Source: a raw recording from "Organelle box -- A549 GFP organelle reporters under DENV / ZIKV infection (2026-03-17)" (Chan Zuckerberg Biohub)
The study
Live A549 human lung adenocarcinoma cells, each well carrying one GFP-tagged organelle marker, were imaged in 3D every 6 h on a spinning-disk confocal, either uninfected or after dengue or Zika virus was added. The collection lets organelle appearance be compared across these conditions.

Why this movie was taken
It is one of nine Zika fields with this marker, all from well D2; fields of one well may overlap and are not independent replicates. Left panel: GFP-tagged H2BC21, a chromatin marker, as a maximum projection that may not span the cells' whole depth (gamma 0.7, fixed contrast, brightest parts can saturate). Right panel: label-free phase of the same field, one plane, reconstructed from brightfield. Scale 0.353 µm per pixel. There are only 5 frames, at 0, 6, 12, 18 and 24 h after the first; filming began a few hours after virus addition (exact delay and dose not given). No channel reports which cells are infected. Cells can move, divide or detach unseen between frames, and bleaching, drift and focus are not corrected. The field was not chosen for what it shows and may be uneventful.

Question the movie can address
Do the number, shape, brightness or chromatin texture of nuclei, and the look of the cells in phase, change or stay the same over 24 h in a Zika-exposed well?

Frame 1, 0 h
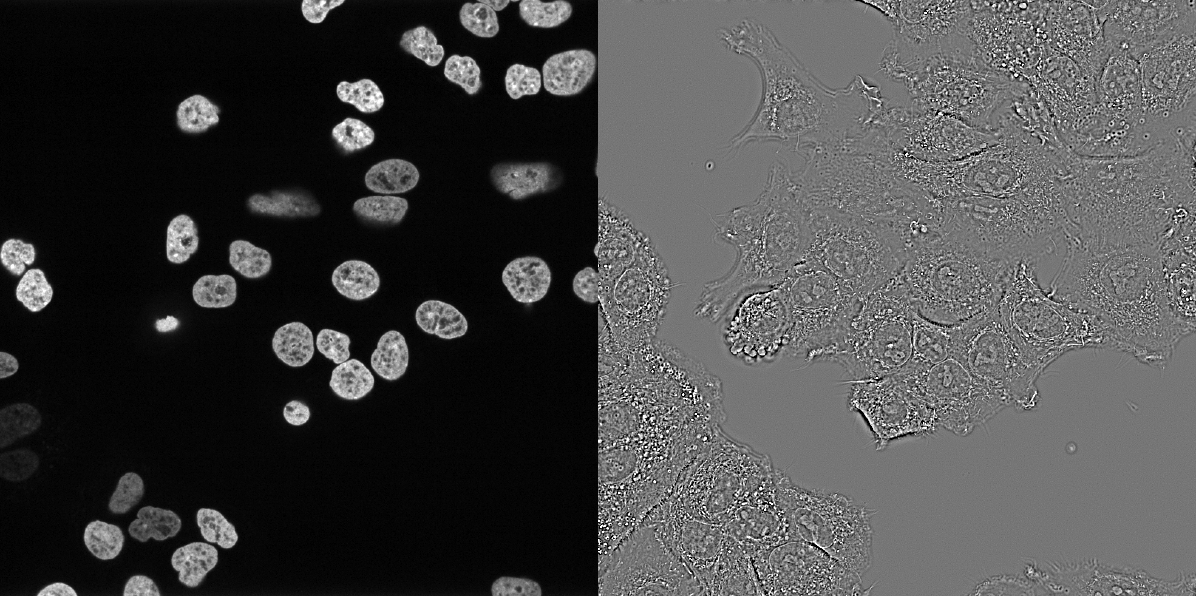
A549 cells are flat, adherent lung carcinoma cells that grow as spreading epithelial islands. H2BC21, a core histone of the nucleosome, carries GFP here, so its signal maps DNA packing: bright where chromatin is compact, dark where nucleoli and other chromatin-poor spaces exclude it. Zika is an RNA virus that replicates on ER membranes in the cytoplasm, but its NS5 protein also gathers in the nuclei of infected cells (PMC6953166). A nuclear change could therefore be direct, or come through stress, cell-cycle arrest or death. The movie asks whether such changes appear over 24 h, though nothing marks which cells are infected.

For now the population looks mostly healthy and in interphase. Nearly all of the roughly 40 nuclei have a smooth or gently lobed outline, a fine chromatin rim and dark nucleolar holes, and phase shows spread, granular cells touching neighbours, with thin protrusions reaching into open space at island edges. Two dim nuclei at one margin probably just express less tagged histone. One cell stands apart: it is rounded and packed with vesicles or blebs, and its chromatin is a small, intense clump. That suggests apoptotic condensation more than mitosis, but its cause is unknown, since some A549 cells die in any culture. A second small, compact nucleus lies at the lower edge of the central island, in a cell still attached.

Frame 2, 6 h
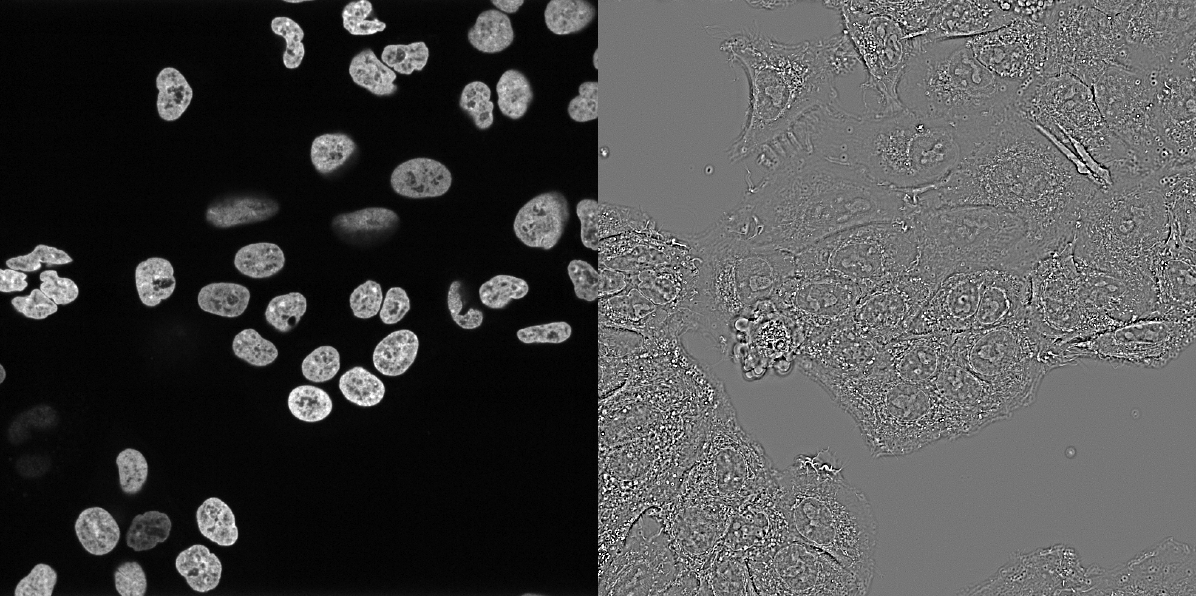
The island cells are spreading and moving rather than dying en masse. The central island has crept across the gap to meet the left-hand one, and its lower border is now a broad, smooth lamella, so actin-driven spreading still works; cell-free area has fallen from about 31% to 25% of the field. Nuclear number has risen only slightly, from about 41 to 47, and 6 h of migration makes most nuclei hard to match. A close-set pair of smaller nuclei in the central island could be recent daughters, but no mitosis was caught.

The rounded cell has broken into a cluster of blebs and its bright chromatin clump is gone, which strengthens the apoptosis reading. The small compact nucleus can no longer be identified; a normal-looking nucleus sits near its place.

More nuclei look indented: one is bent into a crescent, and another has a sharp, round void. In infected A549 cells, Zika replication vesicles can gather on one side of the nucleus (PMC13288479). Such a mass might press on the nucleus, but that is a guess, crowding or vacuoles could do this too, and some nuclei were lobed at 0 h. Chromatin texture elsewhere stays ordinary interphase.

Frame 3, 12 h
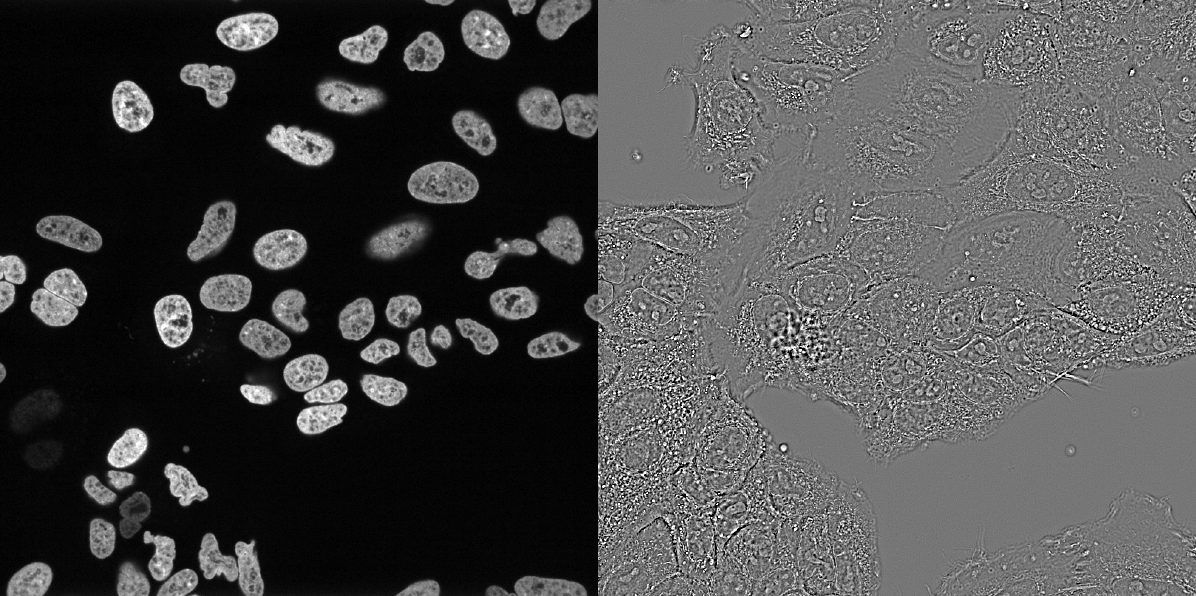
The island appears to be growing despite virus exposure: the field now holds roughly 55 nuclei, up from about 45, and many added ones are small and close-set along the central island's lower edge and in the lower-left group. Division is the likeliest main source, since newly re-formed daughter nuclei are small and irregular, although migration could contribute and no mitotic figure was caught.

Nuclear shapes have become more varied. Some nuclei are lobed, one carries a row of buds along one side, and another has a narrow-necked extension. Recent or faulty mitosis, crowding, or pressure from cytoplasmic structures, including possible viral replication sites, could all do this. Their chromatin remains open and textured, with nucleolar holes, so there is no widespread apoptotic condensation.

The dead cell's bleb cluster has dispersed into dark granules, with faint histone-GFP specks beside an intact nucleus. A neighbour has probably engulfed the remains, as epithelial cells can, though debris lying on top would look similar.

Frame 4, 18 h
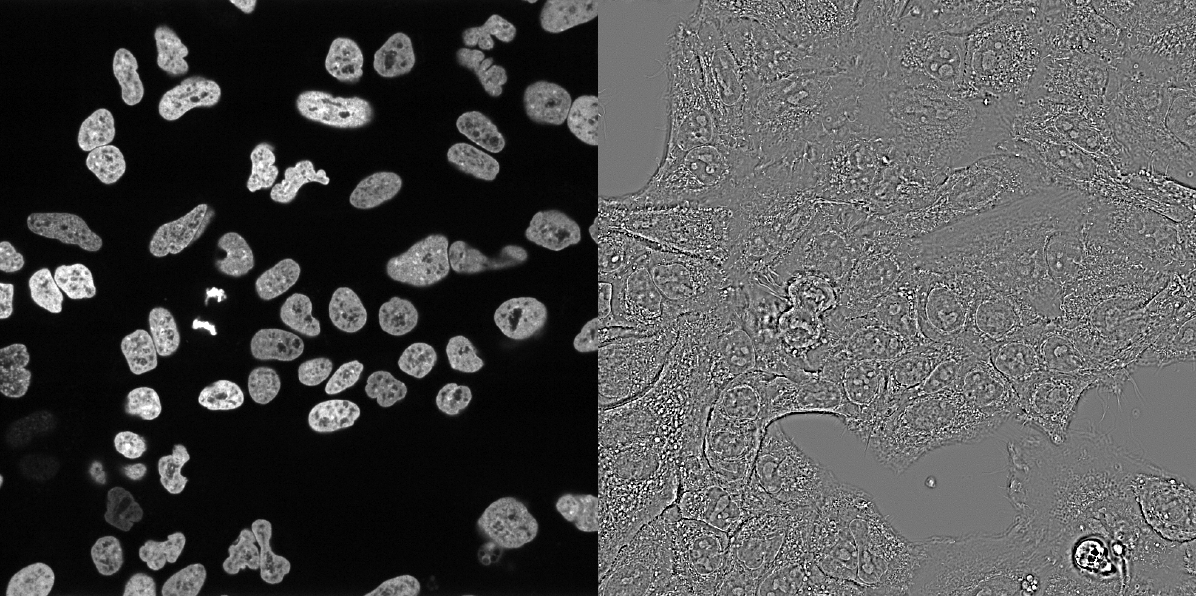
Cells in this Zika-exposed well are still entering and probably completing mitosis. Beside the earlier dead cell's site, two similar, intensely compact, ragged chromatin masses lie about 12 µm apart, one in each lobe of a pinched, blebbing cell, the first likely mitotic figure of the movie. They fit separated sister chromosome sets in late anaphase or telophase, with a cleavage furrow between them, better than apoptotic fragments, which usually form smooth, uneven balls. The strong blebbing leaves some doubt, although dividing cells can bleb too.

The field now holds roughly 70 nuclei, in line with continued division plus some migration. The small, angular nuclei along the central island's lower edge have largely given way to rounder, fuller ones, as expected if daughters decondense and grow. Several strongly lobed nuclei sit in close, similarly bright pairs, as sisters would. Yet what is probably the same pair near the lower edge was already lobed at 12 h, so slow rounding after a normal mitosis is a poor explanation there; faulty division or sustained deformation is possible, and single notched nuclei remain unexplained.

Spreading cells have bridged the gap below the island, splitting it in two and leaving less than half its 12 h area. At lower right, a round, vesicle-filled body with faint histone signal beside an intact nucleus is probably another dying cell or its remains.

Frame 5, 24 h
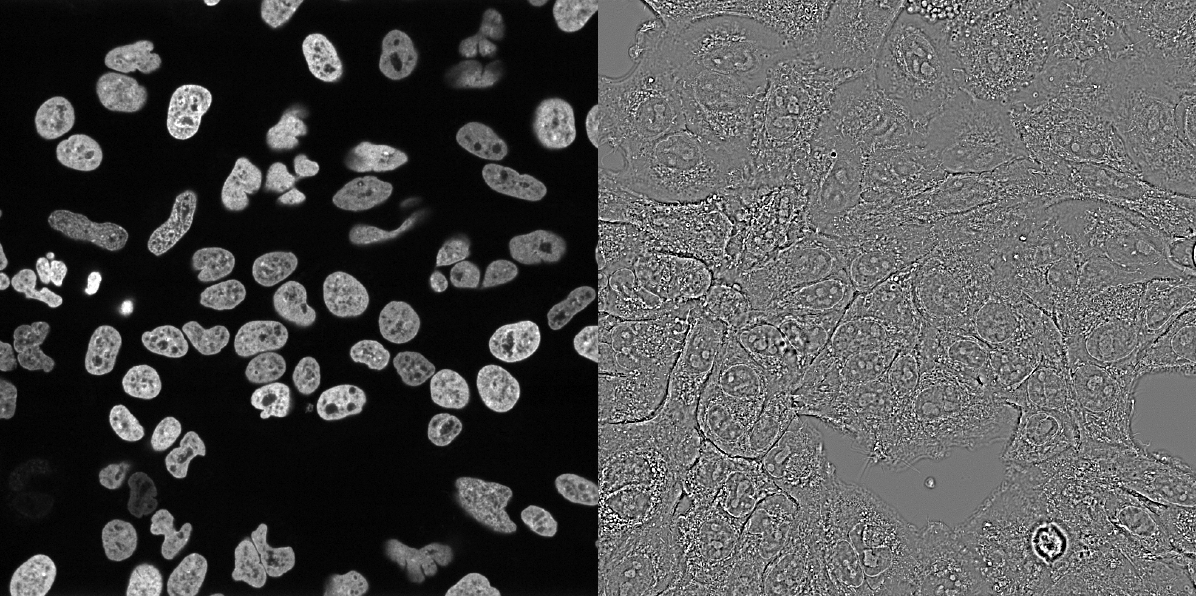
The population keeps expanding and sealing its gaps: the field now holds roughly 80 nuclei against about 40 at the start, and spreading lamellae have cut cell-free space to about 3% of the field. The blebbing, dividing cell has gone, and flat cells with ordinary interphase chromatin occupy its site. This fits completed division, although no daughter can be followed across 6 h. A few dark granules remain there, probably leftovers of the first dead cell, and a round refractile body still lies at lower right without a clear nucleus.

To the left of the division site, two small, smooth, intensely compact chromatin masses lie about 14 µm apart. Phase shows each in a rounded, granular profile, and the two profiles abut, as late telophase daughters would. The masses look unequal, however, and one is blurred, so pyknotic remains cannot be excluded.

Several lobed nuclei have stayed lobed since 18 h, and the close pair near the lower edge probably since 12 h, longer than normal daughters usually need to round up. One nucleus is now three lobes joined by thin bridges, and small nuclear bodies cluster elsewhere, suggesting faulty mitosis or sustained deformation. Zika could contribute, but uninfected A549 fields of this experiment also contain lobed nuclei. Most chromatin remains open, without widespread death.

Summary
A549 cells grow as adherent islands: they spread actin-rich lamellae, divide and remove dying neighbours, while GFP-H2BC21 reports how tightly their chromatin is packed. From 0 to 24 h this population expanded. Nuclei rose from roughly 40 to 80, about a doubling, although migration probably contributed. The central island met its left neighbour by 6 h, its lower gap was bridged by 18 h, and cell-free area fell from about 31% to 3% of the field.

One rounded cell with condensed chromatin at 0 h had broken into blebs by 6 h and dispersed into granules by 12 h, most likely through apoptosis. Many small, close-set nuclei at 12 h suggested recent divisions, and a paired, compact chromatin figure in a pinched cell at 18 h was probably late anaphase or telophase.

Nuclei became more often lobed, indented or clustered from 6 h onward, and some still were at 24 h. Most kept open interphase chromatin with nucleolar holes.

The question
The movie answers the descriptive question partly, and cannot say whether Zika caused any change. Nuclear number rose across all five frames, only slightly at first, and phase shows fuller coverage with flat, spread cells, not widespread rounding or detachment. Two uninfected fields of the same experiment also roughly doubled, so nothing here points to arrested growth. Nuclear shape became more varied: by a rough outline measure, no whole nucleus was strongly indented at 0 h, and about 16-24% were in later frames. Uninfected fields gave about 5-16% at 18-24 h and three other fields of this Zika well 9-26%. These ranges overlap, and one well per condition cannot separate virus from chance. Chromatin texture stayed mostly ordinary, apart from a few compact masses at 0, 18 and 24 h. Typical nuclear brightness ended about a tenth lower, a small change that bleaching, focus or expression could explain. Infection is unmarked, and the first hours after virus addition are missing.

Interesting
1. *Lasting nuclear lobes.* A necked nucleus at 12-18 h has two possible successors at 24 h, a nucleus drawn into a thin tail or a cluster of small bodies, and a lobed pair near the lower edge probably persists from 12 to 24 h. This could mean missegregation, fragile lamina or pressure from viral ER sites. I am confident of the shapes, not the cause or identities. Test with 5-10 min imaging, lamin and ER markers, viral-protein staining and mock wells.

2. *Compact chromatin pairs.* The 18 h pair is probably mitotic. The 24 h pair, some 35 µm away in two abutting rounded profiles, could be another division, pyknosis or even the same masses displaced. Frequent imaging with tubulin and caspase-3/7 reporters would separate these, and show whether blebbing accompanies division.

3. *Local corpse clearance.* Apoptotic remains became granules beside intact nuclei within 12 h, and a few granules remained there at 24 h, suggesting engulfment by neighbours, with moderate confidence. Airway epithelial cells can ingest apoptotic cells (PMC7448217). If the dead cell was infected, uptake could influence viral spread, which is speculative. Test with pH-sensitive corpse labels, membrane markers and a viral reporter.

